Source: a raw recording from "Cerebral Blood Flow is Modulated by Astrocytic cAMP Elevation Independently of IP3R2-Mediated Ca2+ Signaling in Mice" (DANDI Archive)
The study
The authors ask whether a rise in cAMP in astrocytes, the cells that wrap the brain's blood vessels, changes vessel diameter, and whether that needs calcium release through IP3R2. In test mice, astrocytes express bPAC, a bacterial enzyme that makes cAMP under blue light.

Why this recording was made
It is one of many, from the control group compared with bPAC mice. A male C57BL/6j mouse, 11 weeks old, awake, received a 1 s blue-light pulse. Somatosensory cortex is seen from above with a one-photon macroscope. Astrocytes carry Pink Flamindo, which brightens as cAMP rises; vessels are dark and single cells are not resolved. Left: fluorescence at fixed contrast. Right: smoothed change from the first 18 s (mid-grey none, white brighter, black dimmer; -12% to +12%). The clip runs 0 to 119.2 s in 150 frames, about 0.8 s apart, each averaging 4 raw frames; it is an excerpt of a longer recording. Blue light is on from 18.9 to 19.9 s; the even flash then is light leaking into the camera. Motion and bleaching are uncorrected, and blood volume, movement and bleaching also change brightness. Scale is not recorded; the picture may be rotated or mirrored.

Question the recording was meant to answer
In a control mouse, does brightness in the tissue or along the vessels change around the blue-light pulse and, if so, where and when?

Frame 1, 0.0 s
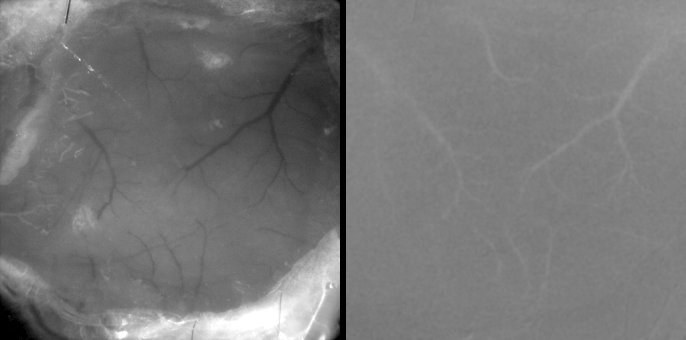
Astrocytes carpet this awake mouse's somatosensory cortex, and their endfeet wrap the vessels that feed and drain it. Pink Flamindo inside them reports cAMP, which adenylyl cyclases make, for instance when noradrenaline acts on Gs-coupled receptors, and which phosphodiesterases break down. The vessels branch across the surface as dark trees because haemoglobin absorbs the light, so a vessel that widens or fills with blood should dim its own track, and one that narrows should brighten it. Arteries do this continually, through smooth-muscle tone, during spontaneous vasomotion and small changes in arousal.

The experiment will test what a 1 s blue pulse does by itself. As a control, this animal presumably lacks bPAC, so light should not drive cAMP synthesis directly; any response would have to come from light, heat, arousal or ongoing physiology.

No light has been given yet. The tissue between vessels sits close to its 18 s average, giving no sign of a large cAMP excursion, but every main vessel tree is brighter than its own average, by up to about 2% along the trunk and about 0.5% in the lower branches. Those vessels probably hold slightly less blood now than they will on average before the pulse, so the vasculature is already fluctuating at rest. Perivascular cAMP or a slight movement could contribute, though the even brightening along whole branches fits vessel calibre better.

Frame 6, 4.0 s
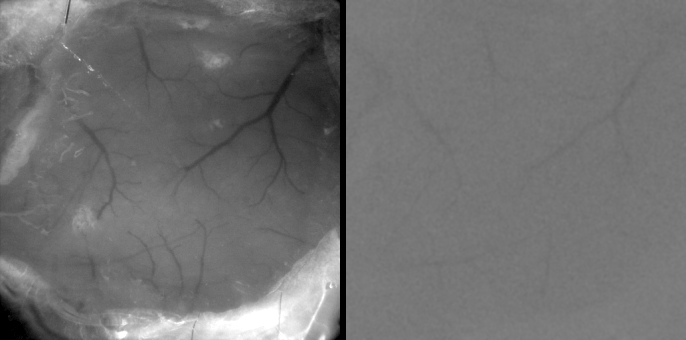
The vascular bed is filling with blood on its own, well before any light. Vessel tracks that began up to about 2% brighter than average fade over about 2 s, match it near 2.4 s, and are slightly darker by 3.2 to 4.0 s. This reversal supports the earlier reading that the vessels held less blood at the start. The fine branches and the lower trees lose their brightness first, with the large trunks last, though weak signals also vanish sooner.

Because separate trees swing together within seconds, a shared drive is likely, such as arousal-linked arterial dilation or a change in blood pressure; local vasomotion alone would be less synchronous. Which vessels are arteries is not certain, and falling oxygenation could also darken veins.

The tissue between vessels dims too, but only by about 1%. More blood in unresolved capillaries could explain that as well as a small drop in astrocyte cAMP. Any later response must stand out from this resting swing.

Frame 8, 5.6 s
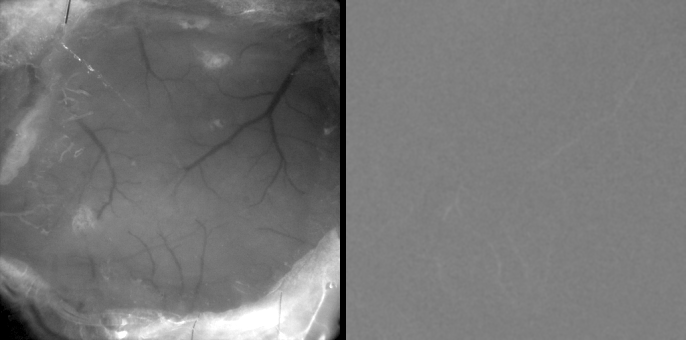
The vessels are emptying again, so the resting swing has reversed without any light. At 4.8 s the large trunk's darkening is already weaker, while the upper and left trees still hold some extra blood. By 5.6 s the trunk, the lower branches and the far end of the left tree are faintly brighter than average, and the upper tree has merely returned to it. Smooth-muscle constriction or a drop in blood pressure could both lower vessel blood volume this way.

Bright to dark to faintly bright took about 5 to 6 s, somewhat faster than the roughly 0.1 Hz vasomotion described in other awake-mouse work, but one cycle does not establish a rhythm.

The tissue dips slightly further at 4.8 s, then regains about 1% nearly everywhere within 0.8 s, back to its average. Astrocyte cAMP would probably not recover so quickly and evenly, so blood volume, or a small movement or illumination change, now seems the better explanation for the dip.

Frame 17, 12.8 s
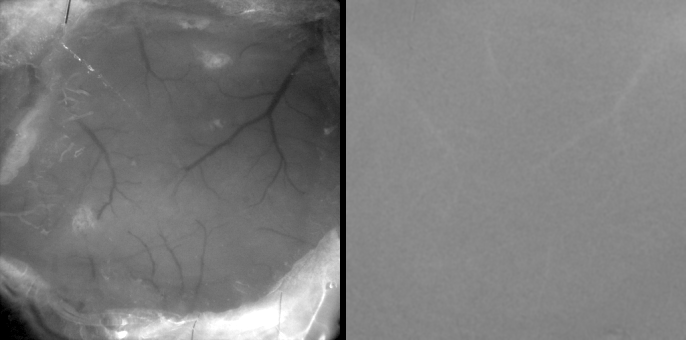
The vessels go through a second resting fill-and-empty cycle, still before any light. The emptied state lasts only until 6.4 s: by 7.2 s the trunk, left and upper trees and, more weakly, the lower branches have all darkened together, within about 0.8 s, as expected if all are gaining blood. The filling eases near 8.8 s, deepens again at 9.6 s and is gone by 10.4 s, and the trunk, left and upper trees are brighter than average from about 11 s to the end of this interval, with the lower branches changing little. The deepest fillings lie about 6 s apart and the bright phases about 7 s, which strengthens the case for recurring vasomotion or a shared arousal or pressure drive, though two cycles cannot separate these.

By 12.8 s the tissue is also about 1 to 2% brighter, most toward the upper edge and around the trunk's origin. Less blood in unresolved vessels could explain this; a modest astrocyte cAMP rise remains possible, but the bone margins beside the cortex brighten by up to about 0.9% as well, so part of the rise is scattered light, illumination or movement. It warns that the pre-light baseline is not flat.

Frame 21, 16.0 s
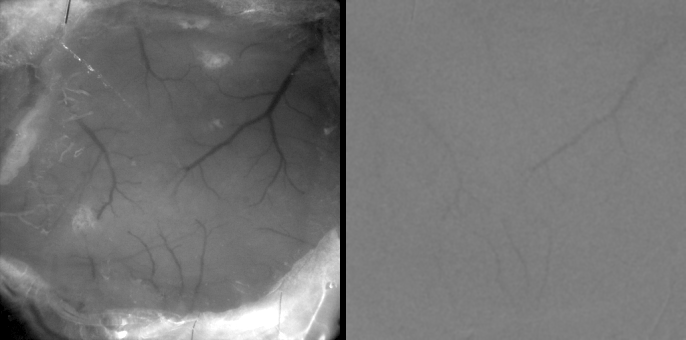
The vessels are filling with blood for a third time at rest, about 3 s before the light. The large trunk and upper tree stay brighter than average through 14.4 s, match it at 15.2 s and then change quickly: by 16.0 s the trunk, left tree and lower branches are all darker, while the upper tree has barely passed its average. Dark phases now recur roughly every 6 s, which strengthens the case for a shared oscillation in arterial tone, arousal or blood pressure.

The tissue loses its 1 to 2% excess over the same 3 s and ends slightly below average, with the area around the trunk's origin swinging furthest. That reversal alongside the vessels weakens the idea of a modest astrocyte cAMP rise and favours blood volume in unresolved vessels, perhaps with slight brain movement.

If the rhythm continues, the vessels would probably be emptying near the pulse, so vessel brightening then could mimic light-evoked constriction.

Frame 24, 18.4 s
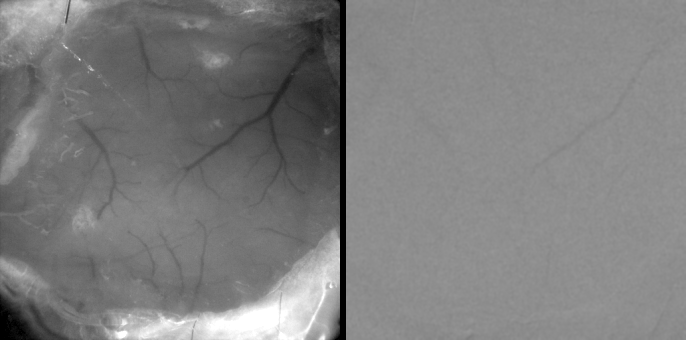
The vessels hold their third resting filling right up to the pulse, and only the finer branches have clearly begun to give it back. The upper tree joins the trunk and left tree in darkening by 16.8 s, while the lower branches have largely lost their extra darkness by 17.6 s. At 18.4 s the trunk still keeps most of its extra darkness relative to the tissue beside it; it looks closer to its own average only because the whole field has just brightened. Smooth-muscle tone or pressure probably still drives this, so the predicted emptying lags in the trunk, left and upper trees.

The tissue stays slightly below average through 17.6 s, then rises to about 1.3% above it by 18.4 s. The bone margins rise by nearly the same amount, so this is almost certainly the first blue light leaking into this frame's averaging, and neither astrocyte cAMP nor capillary blood volume is needed to explain it. The pulse therefore arrives on a vascular bed that is still partly filled.

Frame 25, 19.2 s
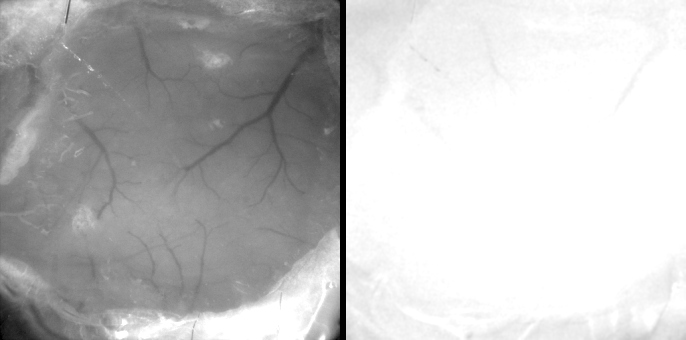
The blue pulse is now reaching the cortex, and leaked light hides whatever the astrocytes and vessels are doing. Most of the tissue passes the +12% limit within one frame, and the bone and window margins, which should lack sensor-bearing astrocytes, brighten too. Astrocyte cAMP normally builds over seconds, through cyclase activity outpacing phosphodiesterase, so a jump this fast that spreads beyond the brain fits leaked light.

Stretches of the upper trunk and upper tree gain less than the tissue beside them. Haemoglobin absorbs blue light strongly, so blood probably returns less of the leak; leftover filling from the third resting cycle could add to this, but dilation cannot be inferred.

The informative test comes after the light goes off. In other work, some mApple-based red sensors, the family Pink Flamindo belongs to, changed brightness after blue light without any ligand, so even a lingering glow would not by itself prove cAMP.

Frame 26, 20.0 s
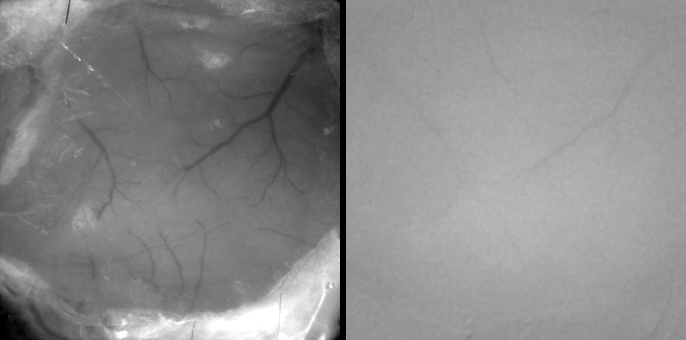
Within 0.8 s the cortex loses most of the flash, as expected if leaked light produced the bulk of it. The tissue is still about 4% above its pre-light average, most in the lower central cortex, while the surrounding margins keep only about 2%.

Some of this remainder is the tail of the pulse, since the frame's averaging can include light from before 19.9 s. Leak alone does not account for its shape, though: the central cortex keeps about 31% of its flash and the margins about 20%, whereas the first trace of leak at 18.4 s was equally shared. About 1.5% therefore seems to persist in the sensor-bearing tissue itself. A brief light-induced change in Pink Flamindo is the likeliest cause, because it is built on mApple (PMC5544736), and mApple-based calcium sensors brighten transiently after blue light without any ligand (PMC4846379). An early cAMP rise, or another brief tissue glow, cannot be excluded from one frame.

The large trunk and upper tree, and more faintly the left tree, remain darker than the tissue beside them by about as much as at 18.4 s. Blood retained from the third resting filling explains most of this without a light-evoked dilation, and there is no sign yet of constriction.

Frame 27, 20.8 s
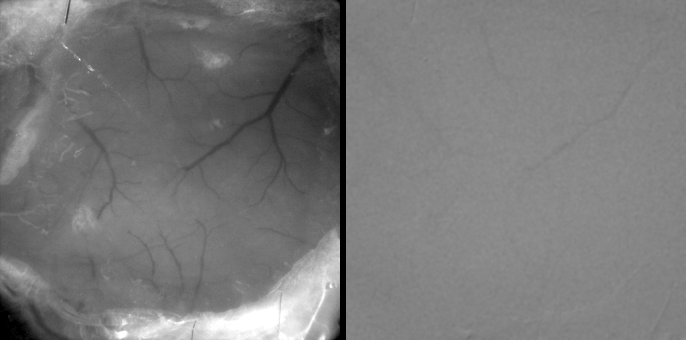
With the blue light off, the astrocytes show no large cAMP rise in the first second. The cortex loses most of its 4% excess within 0.8 s, but not evenly: the central tissue is still about 0.8 to 1% above its pre-light average, while the margins are within about 0.3%. Because this residue keeps the same central pattern with no blue light left to leak, it supports a small glow from the tissue itself at 20.0 s, now about 0.5% beyond what the margins show. Purified R-GECO1, another mApple-based sensor, relaxes from blue-light photoactivation with time constants of about 0.6 to 1 s (PMC3586699), which fits this decay; a real cAMP rise would have to be cleared unusually fast. The residue is within the size of the resting swings, so its pattern is the evidence more than its height. A slower cAMP response could still develop.

The large trunk stays slightly darker than the tissue beside it, with fainter traces along the upper and left trees. Some of the contrast during the flash was therefore blood retained from the third resting filling, as well as leak absorption. The trunk's emptying is still delayed, and nothing yet separates a light-evoked dilation from that carry-over.

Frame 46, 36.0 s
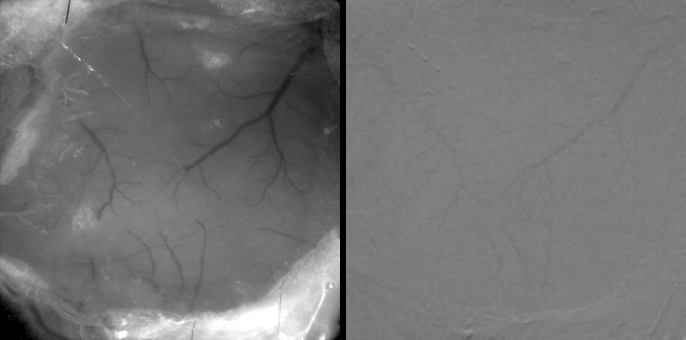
The vessels hold part of their third filling for about 11 s after the pulse, then return to filling and emptying, while the astrocytes show no sustained cAMP rise. From 20.8 to 31.2 s the trunk, upper and left trees stay slightly darker than average, with only brief easings near 23.2 and 30.4 s; the lower branches are already near theirs. The trees then empty together from 32.0 s, are brightest at about 33.6 s, and are dark again by 36.0 s, joined by the lower branches.

The hold is longer than any filling seen before the light, but it began at 16.0 s, before the pulse, and does not deepen after it. A weak light effect that prolonged it cannot be excluded, though continuing changes in arterial tone, arousal or pressure are enough to explain it, and the later reversal argues against a lasting dilation or constriction.

The small central glow fades to nothing by about 22.4 s, and the tissue then stays within about 0.7% of baseline, ending slightly below it, so a build-up of cAMP over seconds is not evident. Fine relief along the bone margin suggests slight movement, which may sharpen some vessel edges but hardly explains whole branches reversing.

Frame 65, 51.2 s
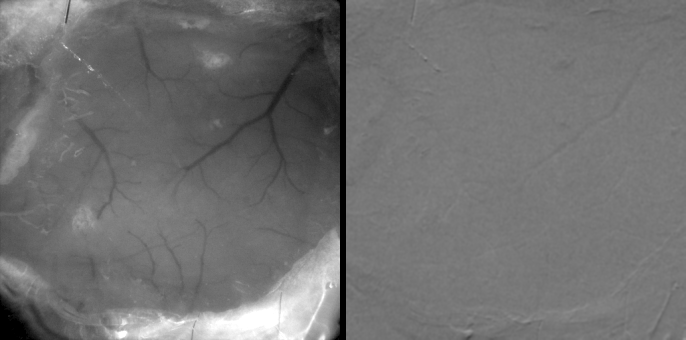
The larger vessels hold slightly more blood than average for most of the period 16 to 31 s after the pulse, with brief releases, and the astrocytes still show no cAMP rise. The trunk's extra darkness fades at 37.6 s, returns by 39.2 s, is nearly absent at 40.8 s, returns by 42.4 s, and eases again at 45.6 and 48.8 s, when parts of the left tree and lower branches brighten faintly. It is weakly dark at 51.2 s. The upper and upper left trees follow the same course. Ongoing changes in arterial tone or blood pressure remain the likeliest cause, since the easings recur every 3 to 5 s.

Paired light and dark edges now flank parts of the trunk, and relief persists at the bone margin. Cortex and bone move by the same small amount, far less than the trunk's width, so the head or the optics has shifted slightly; the brain has not visibly moved within the skull.

The tissue ends about 0.6% below baseline after touching 0.9%, and the bone margins dim as much, which favours bleaching, movement or illumination over a fall in cAMP. The bright patch beside the upper tree has dimmed locally; movement or bleaching could explain that.

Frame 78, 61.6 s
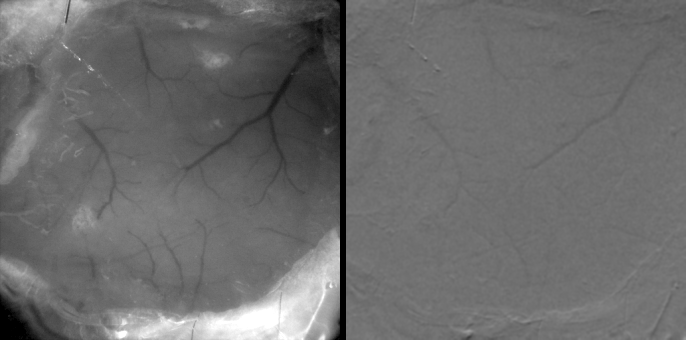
The vessels complete another full cycle 31 to 42 s after the pulse, the clearest since the light, while the astrocytes show no sustained cAMP rise. The trunk, upper and left trees hold extra blood at 52.8 s, then empty from 56.0 s until the trunk, its side branches and the other trees are all brighter than average, most at 57.6 to 58.4 s. By 60.0 s a side branch of the trunk has lost its brightness while the trunk is still faintly bright, and by 61.6 s all the trees, including the lower branches, have refilled.

Whole branches running in different directions change together, so blood volume explains this better than the slight displacement suspected last time. The dark phases are now about 9 s apart, slower than the earlier 6 s and closer to typical vasomotion, so the rhythm is irregular; fluctuating arousal or pressure could also drive it.

The tissue peaks near baseline at 56.0 s, before the vessels are brightest, and ends 1 to 2% below. Capillary blood volume out of step with surface vessels, movement or bleaching could explain this; a small cAMP change cannot be excluded.

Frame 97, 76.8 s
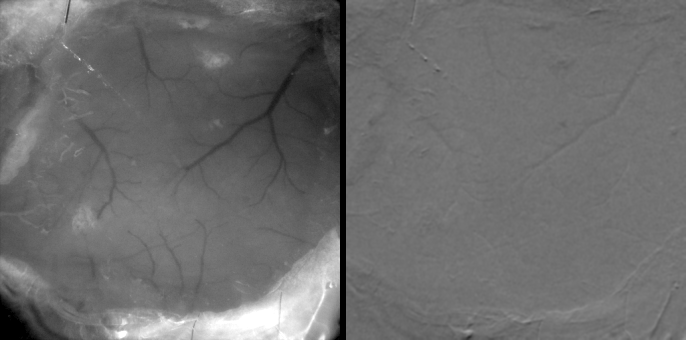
The vessels fluctuate less from 42 to 57 s after the pulse, and the large trunk holds slightly more blood than its pre-light average throughout. Its darkening weakens at 64.0 s, partly returns by 66.4 s, eases at 69.6 to 72.0 s, strengthens at 74.4 s and eases again by 76.8 s, without the bright phase seen at 58.4 s. The lower branches lose most of their extra darkness by 64.0 s.

A light edge now runs beside the trunk, as a slow shift of the whole preparation would produce; cortex and bone have moved together by about a twentieth of the trunk's width. Allowing for that shift leaves the trunk's darkness almost unchanged, so the offset is probably real blood volume, set by arterial tone or pressure. A late light-evoked dilation is unlikely, because the trunk had brightened above average in between.

The astrocytes show no cAMP rise: the tissue stays about 1 to 1.5% below baseline, and the bone margins have dimmed by a similar amount, favouring bleaching, illumination or movement.

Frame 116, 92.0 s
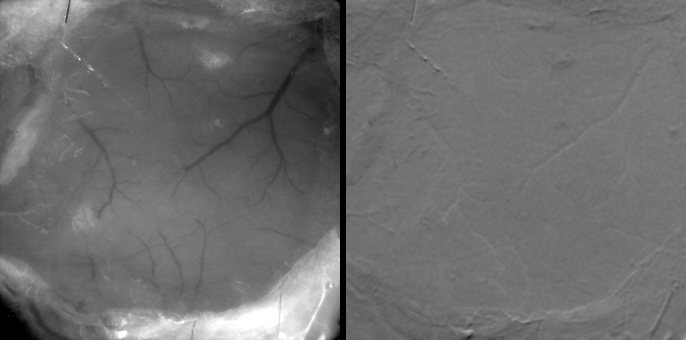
The vessels make only small exchanges of blood 57 to 72 s after the pulse. All the trees briefly lose blood at 78.4 s and refill by 80.0 s; the trunk, left and upper trees stay filled through 81.6 s, lose much of it by 84.8 s, and the trunk and upper left tree darken weakly again at 87.2 to 89.6 s. By 92.0 s the trunk's branches, the lower end of the left tree and some lower branches are slightly brighter than their pre-light averages. Fluctuating arterial tone or pressure still explains swings shared by trees that run in different directions.

The trunk increasingly shows a dark edge on one flank and a light edge on the other, because the whole preparation, bone included, is slowly shifting. The shift accounts for these edges but not for the trunk's overall darkness, which persists when it is allowed for and shrinks toward the end. The final brightening is too small to be good evidence of constriction.

The astrocytes show no lasting cAMP change: the tissue wavers by about 1%, within 2% below baseline, and the bone margins drift with it, which favours bleaching, illumination or blood volume.

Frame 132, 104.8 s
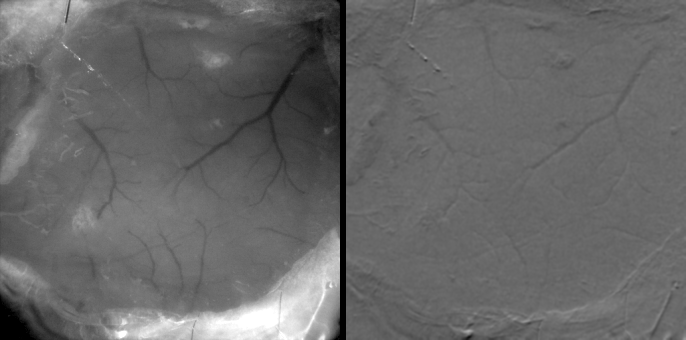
The vessels refill together abruptly 82 to 85 s after the pulse, after about 10 s in which the trunk hovered near its average, with a small filling at 95.2 s, and the lower branches held slightly less blood. The lower end of the left tree stays brighter than its pre-light average for most of that time, and by 100.8 s the trunk's flank, its descending branch and several lower branches are brighter too. Between 102.4 and 104.8 s the trunk, upper tree, left tree and some lower branches all turn darker than average. A brisk, shared arterial dilation, perhaps tied to arousal or movement, would do this, as would a rise in blood pressure; the animal's behaviour is not shown.

The displaced edges hardly change as whole branches reverse, so these reversals are genuine changes in blood volume.

The tissue rises to within about 0.5% of baseline by 102.4 s, then drops about 1.7% as the vessels fill. That timing favours capillary blood volume over astrocyte cAMP. So late a refilling, resembling the pre-light cycles, is not evidence of a light response.

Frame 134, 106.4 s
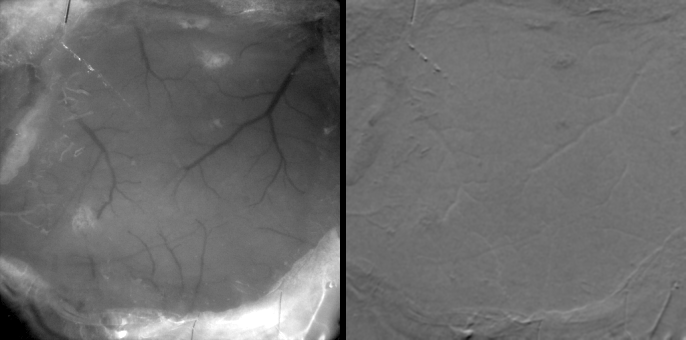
The vessels give up the blood they had just taken in, most of it within 0.8 s and about 86 s after the pulse. By 105.6 s the trunk has lost its broad darkening and keeps only paired dark and light edges, the upper tree has nearly matched its average, and the lower left tree, the trunk's descending branch and several lower branches are brighter than theirs. Little more changes by 106.4 s, except that the lower branches fade slightly.

The filling thus lasted only about 2 to 3 s. Arterial smooth muscle usually relaxes and recovers more slowly, so a passing rise in arterial or venous pressure, perhaps from movement or straining, is at least as likely as a brisk dilation. The speed is not unusual for this animal: before any light, the vessels emptied by a similar amount within 0.8 s at 5.6 and 10.4 s. Whatever drives these quick releases was therefore already at work at rest. The edges that remain reflect the standing displacement of the whole preparation.

The tissue regains about 1% evenly as the vessels empty, which again fits capillary blood volume better than astrocyte cAMP. Nothing here points to the light.

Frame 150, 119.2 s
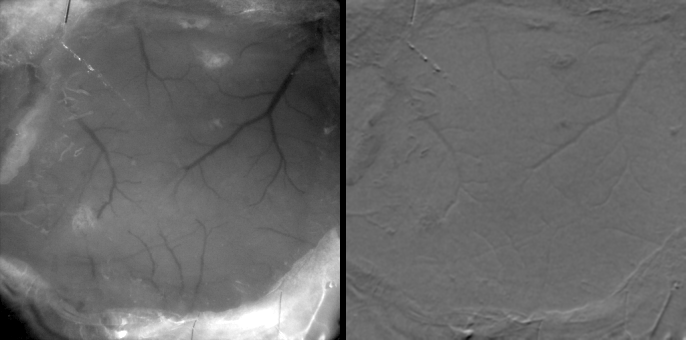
The vessels go through their largest emptying since the first frame and then refill abruptly, 86 to 99 s after the pulse. At 108.8 s the trunk and upper tree are close to average, and after a small filling at 109.6 s the vessels start to empty, though the left tree is still slightly dark at 110.4 s. By 112.8 s every tree is bright, and at 113.6 s the brightening peaks, about as strong as at 0 s. It is still about half as strong at 115 to 117 s, then is lost within 0.8 s, and by 118.4 to 119.2 s the trunk, upper and left trees hold extra blood. The several-second emptying fits changing arterial tone, while the quick refilling fits a pressure change at least as well.

The tissue brightens to about 0.8% below baseline at 114.4 s, just after the vessels' peak, and again at 116.8 s, then falls about 1% as they refill, favouring blood volume over astrocyte cAMP.

Across the clip, the pulse is followed by leaked light and a small central glow lasting 1 to 2 s, probably from the sensor itself. Vascular swings precede and outlast it, with no sustained cAMP rise or vessel response evident; one trial cannot exclude small effects within them.

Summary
Astrocytes sense neuromodulators such as noradrenaline partly through cAMP, and their endfeet wrap vessels whose smooth muscle sets blood flow. Pink Flamindo reports that cAMP, while haemoglobin darkens vessels as they fill. In this awake control mouse, blood volume fluctuated throughout. Vessel trees began slightly emptied, filled by about 3 to 4 s, and went through two further fillings before the light, roughly 6 s apart. The third began by 16.0 s and was partly held until about 31 s, across the pulse. Leaked light raised brightness across cortex and margins at 19.2 s. At 20.0 s the central cortex kept more of it than the margins did, and this small excess was gone by about 22.4 s. Filling and emptying then continued, with clear emptying near 58 s and, largest, at 113.6 s, and an abrupt filling at 102.4 to 104.8 s. Shared changes in arterial tone, arousal or blood pressure probably drove them. The tissue stayed within about 2% of baseline, drifting slightly down together with the bone margins and without a sustained cAMP rise, while a slow shift of the whole preparation, cortex and bone alike, put paired edges on vessels and bone.

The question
Brightness changes around the pulse in two ways. Leaked light dominates: a trace at 18.4 s, widespread at 19.2 s, partly present at 20.0 s. On top of it the central tissue keeps about 1.5% at 20.0 s, 0.5% at 20.8 s and 0.25% at 21.6 s. Three other awake controls also show it at 20.0 s (0.75 to 1.8%), two of them still 0.5% at 20.8 s. That brevity fits photoswitching of an mApple-based sensor (PMC4846379, PMC3586699) better than cAMP, though Pink Flamindo itself brightened little under blue light in cultured cells (PMC5544736). In a bPAC mouse of the same study the tissue instead stays about 7 to 9% up from 20.8 to 36 s and the vessels darken and stay dark; neither happens here. The trunk is slightly dark until about 31 s, but this continues the filling seen at 16.0 s. The movie answers partly. It argues against a large or lasting light response, with 20.8 to 36.0 s most informative. It cannot exclude events hidden during the flash, a slight prolonging of the third filling, or effects of about 1%, because resting swings and drift are as large and this is one trial.

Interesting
1. Separate vessel trees fill and empty together, sometimes every 5 to 9 s and sometimes holding a partial filling for 15 s or more. A shared drive, such as arousal or systemic pressure, could synchronise them. I am confident of the synchrony, not the cause. Recording pupil, whisking, heart rate and blood pressure alongside vessel diameter would test it.

2. The vessels sometimes release or take up most of a filling within 0.8 s, before the light (5.6, 7.2 and 10.4 s) as well as long after it (105.6 and 117.6 s). That seems quick for arterial relaxation and recovery, so passing pressure changes from movement or straining are possible. Confidence in the speed is high, in the cause low. Body video, with arteries and veins identified and measured at higher speed, could separate these.

3. The tissue often dims as vessels fill, by about 1 to 2% (16.0, 104.8 and 119.2 s), yet it peaked before the vessels were emptiest near 58 s and just after them near 114 s. The bone margins swing too, mostly less than the cortex, so scattered light or illumination adds to capillary blood volume, and small cAMP changes may contribute. I am fairly sure of the coupling and unsure of the lags. Reflectance haemoglobin imaging and a cAMP-insensitive red sensor would help, and the latter would also test whether the brief glow after the pulse needs cAMP.

